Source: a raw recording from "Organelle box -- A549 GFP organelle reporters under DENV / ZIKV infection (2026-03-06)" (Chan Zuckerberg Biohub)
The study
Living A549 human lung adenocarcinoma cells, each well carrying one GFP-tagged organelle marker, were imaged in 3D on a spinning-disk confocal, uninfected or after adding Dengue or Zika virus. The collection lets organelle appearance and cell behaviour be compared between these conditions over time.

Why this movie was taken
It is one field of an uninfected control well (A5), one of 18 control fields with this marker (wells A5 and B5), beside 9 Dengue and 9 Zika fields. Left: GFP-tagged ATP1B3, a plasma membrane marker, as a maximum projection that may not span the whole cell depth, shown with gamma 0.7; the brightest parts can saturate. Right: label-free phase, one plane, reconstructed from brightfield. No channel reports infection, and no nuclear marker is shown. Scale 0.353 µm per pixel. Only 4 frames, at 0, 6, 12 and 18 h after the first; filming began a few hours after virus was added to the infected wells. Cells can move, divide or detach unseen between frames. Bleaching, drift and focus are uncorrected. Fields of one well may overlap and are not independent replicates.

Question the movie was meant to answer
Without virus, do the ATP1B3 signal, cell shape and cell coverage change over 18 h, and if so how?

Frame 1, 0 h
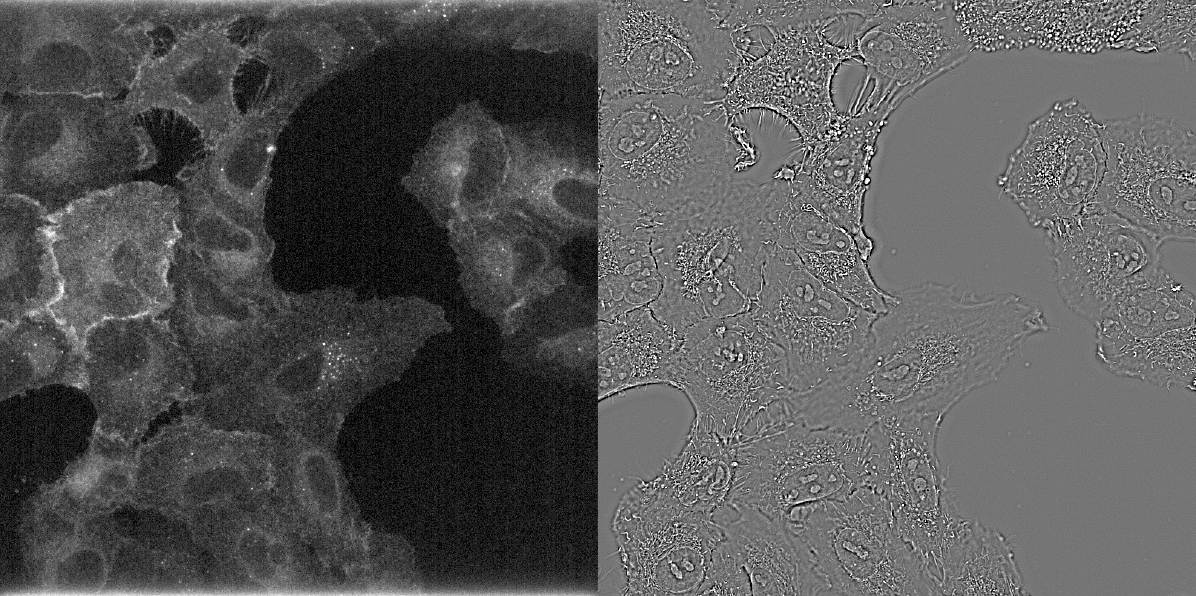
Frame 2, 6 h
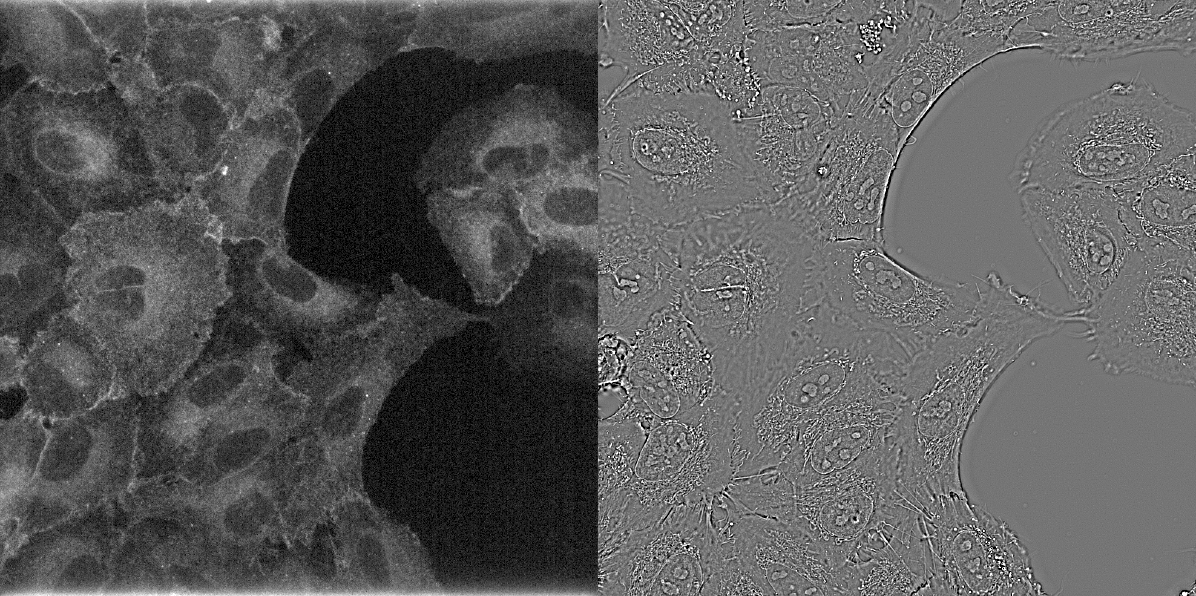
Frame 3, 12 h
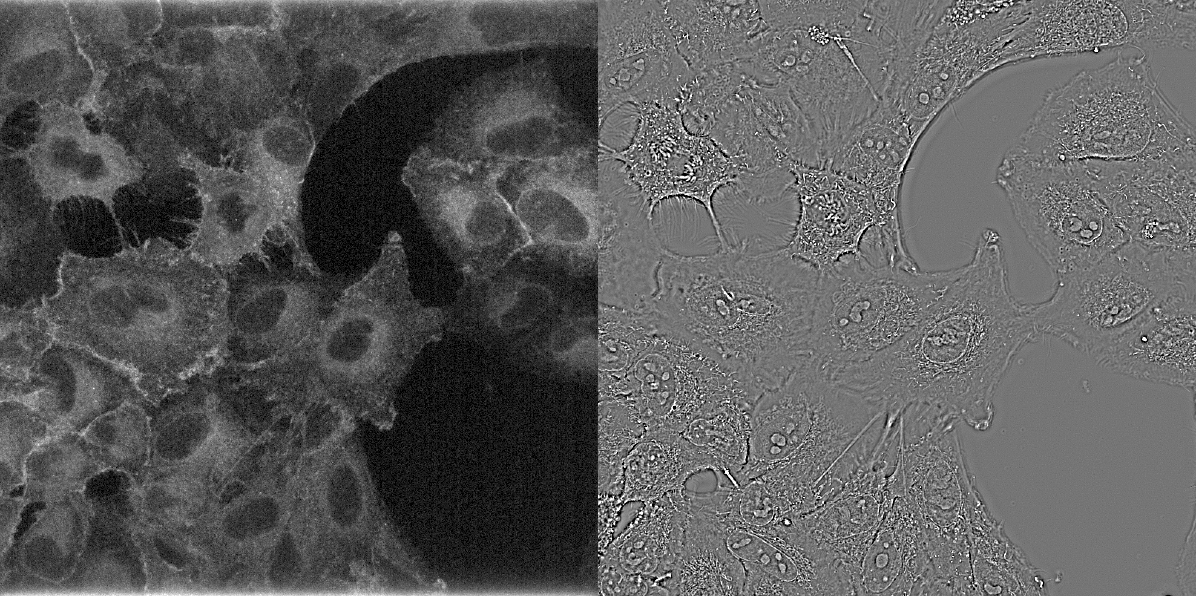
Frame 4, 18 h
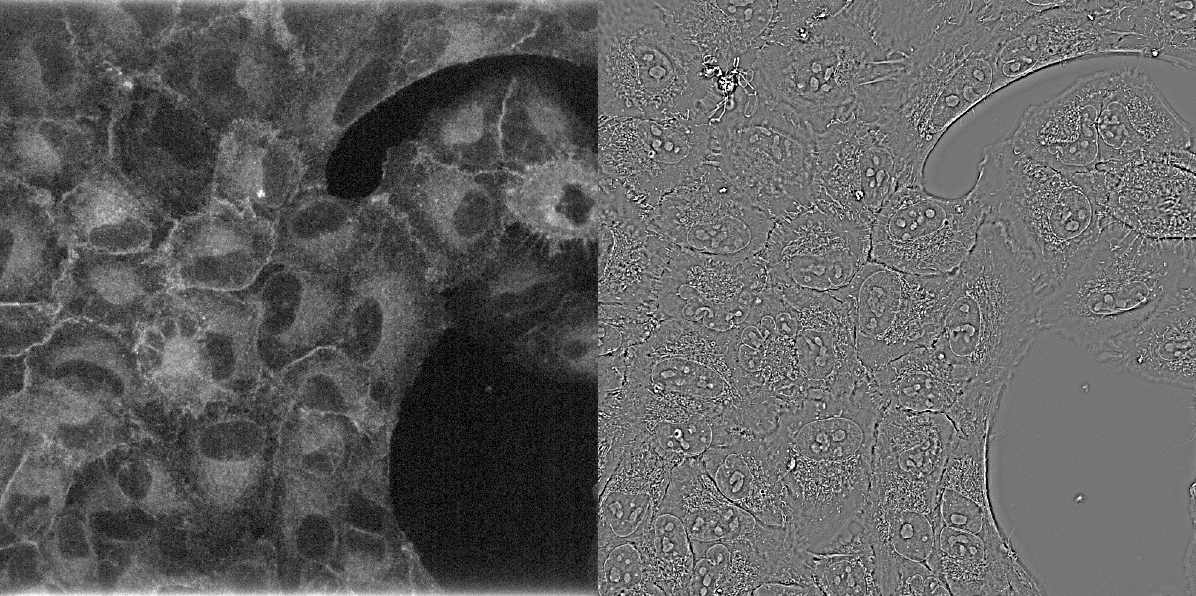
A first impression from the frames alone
Rosette of small nuclear lobes around one intense ATP1B3 pool. The frames show several small, rounded, dim compartments with ATP1B3-positive rims arranged in an arc, with a larger nuclear profile on the other side, all around one compact bright pool. Phase shows nucleoli in these compartments, so they are probably nuclear. Established knowledge: abnormal mitotic exit can leave lobed or multiple nuclei, and microtubule forces from the centrosome region can lobulate nuclei in interphase. Inference: either a multipolar or slipped division, possibly of the two-nucleus cell seen earlier, or an interphase nucleus pulled into lobes around a dense Golgi and centrosome region. The rims may be ER or nuclear-envelope membrane carrying ATP1B3. Such a nucleus in an uninfected well matters because it could be misread as a viral effect elsewhere.

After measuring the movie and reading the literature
Lobed nucleus wraps bright centre in uninfected cell
In one uninfected lung cancer cell, seen in one frame, four small nucleus-like compartments sit in an arc around a bright, granule-filled patch of cytoplasm; an ordinary error of cell division or nuclear shaping could explain it, but neither was seen happening.

The deciding tests, a DNA or lamin label, the z-stack and frames between 12 and 18 h, are not available. What follows describes one cell in one frame.

At 18 h, in the left part of this uninfected A549 sheet, one cell carries four small rounded compartments in an arc around a bright, granular patch of cytoplasm. The phase plane shows four smooth outlines, each with a nucleolus-like body, and the ATP1B3 projection shows dim lumens separated by bright septa at matching places, judged by eye. They measure 21-51 µm² each, about 157 µm² together, against 250 µm² for an ordinary neighbouring nucleus. They are probably nuclear. Whether they are lobes of one nucleus or separate small nuclei cannot be decided. The maximum projection could brighten septa and superpose layers, but could not draw the outlines in the single phase plane.

The pool is 1.35-1.47 times brighter than three other perinuclear pools and not saturated on display, but another interior peak in the frame equals it. Other cells also hold a compact ATP1B3-positive zone against an indented nucleus. Beta subunits pass through ER and Golgi (abstracts), so an internal pool is expected; calling it Golgi or centrosome is untested. The larger nucleus opposite the arc may belong to a neighbour (inference).

The adjacent cell has a milder lobed crescent nucleus around its own pool, a detail absent from the first report. The two may be sisters of one faulty division. A bright cell with a large folded or bipartite nucleus lay near their midpoint at 12 h, and two mitotic figures stood elsewhere. But no abnormal division was seen, drift and migration are uncorrected, and area does not discriminate. I give abnormal mitotic exit about 50% and interphase lobulation about 33%.

Other measurements went against a stronger claim. Counting GFP dips along the arc failed its control: random arcs do as well in 23% of 1,465 cases. Unblinded screening by eye found 0 four-part rosettes in 5 other movies, with milder lobed or crescent nuclei in 2. No rate follows.

The record has no paper and does not mention nuclear shape. The nearest opened paper, PMC13672370, shows deformed nuclei after induced mitotic slippage, with microtubule bundles in the clefts. PMC12863304 reports both small-nucleus clusters after division and interphase deformation under paclitaxel. What remains new is one spontaneous, unlabelled example. Its use is as a caution: Zika and Dengue form a compact juxtanuclear viroplasm, and Zika bends the nucleus (PMC8699624); this control field shows that a bright pool beside a misshapen nucleus can occur without added virus.

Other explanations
1. Interphase lobulation, for example by microtubule pulling, without recent abnormal mitosis: about 33%. For: other nuclei in this and other movies are indented round perinuclear pools. Against: those show one or two indentations, not four separate-looking compartments. Microtubules were not imaged. 
2. Overlapping cells or neighbour folds making the four compartments: about 8%. Against: closed outlines, each with a nucleolus-like body. In the Dengue field a cluster of small nuclei (x 250, y 410, 18 h) was divided by bright GFP cell borders, so it was read as separate cells; the bright septa here keep this rival open. For the larger opposite nucleus alone, belonging to a neighbour is about 60%. 
3. Vacuoles or an engulfed dying cell: about 5%. Against: nucleolus-like contents, no strong refractile contrast. 
4. Projection or display effects creating the pattern: about 4%. The maximum projection can brighten septa, fill lumens and superpose layers, and gamma lifts dim signal; it cannot make the outlines in the separately reconstructed single phase plane. It could make joined lobes look separate or the reverse. 
A viral cause is unlikely given the uninfected label, which no channel verifies.

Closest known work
Nearest: PMC13672370 (opened at passages). Mitotic slippage in RPE-1 gives newly born tetraploid nuclei with strong deformation and microtubule bundles at invaginations; megakaryocytes have one multilobulated nucleus. Same: deformed, lobed nuclei after abnormal exit. Differs: induced, DNA and tubulin labelled. What is left as new is only one unlabelled example in an untreated A549 cell, with an ATP1B3-bright pool at its centre. 
PMC12863304 (opened at passages): paclitaxel causes interphase nuclear deformation, while multimicronuclei arose right after division and never in interphase. Differs: drug. 
PMC4350100 (opened at passages): YB-1 knockdown gives lobulated nuclei in about 20% of cells by faulty envelope reassembly, reduced by low nocodazole; it already notes lobulated nuclei in some cancer cells. 
PMC8035210 (opened at passages): multinucleated, misshapen and micronucleated RPE1 cells after CENP-E inhibition. 
PMC8699624 (opened at passages): Zika and Dengue make a compact juxtanuclear viroplasm near centrosome and Golgi, with a bean-shaped nucleus described for Zika. A possible look-alike; differs in cell line and in having a concave nucleus, not four compartments. 
PMC7290758 (opened at passages): Golgi compact round the centrosome in G1 of RPE1. 
PMC8192048, PMC7073107 (abstracts only): Na,K-ATPase beta subunits pass through ER and Golgi.

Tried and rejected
GFP dip counting as a stand-alone detector: failed its control (23% of random placements do as well). Tracing the rosette to a parent: not possible at 6 h steps; the folded cell, two mitotic cells and a small cell near (115, 430) at 12 h were inspected, none can be linked. Control against infected frequency: 1 rosette in 6 movies is too few, and infection of single cells is unknown. A Zika cell that resembled a rosette in phase (ZIKV_6, x 230, y 500, 18 h) was a crescent nucleus round a pool in GFP. A Dengue cluster (x 250, y 410, 18 h) had GFP cell borders between nuclei. No baseline rate in untreated A549 was found; the last three searches were refused. Not run: phase/GFP correspondence with shifted outlines, as the call limit was reached.

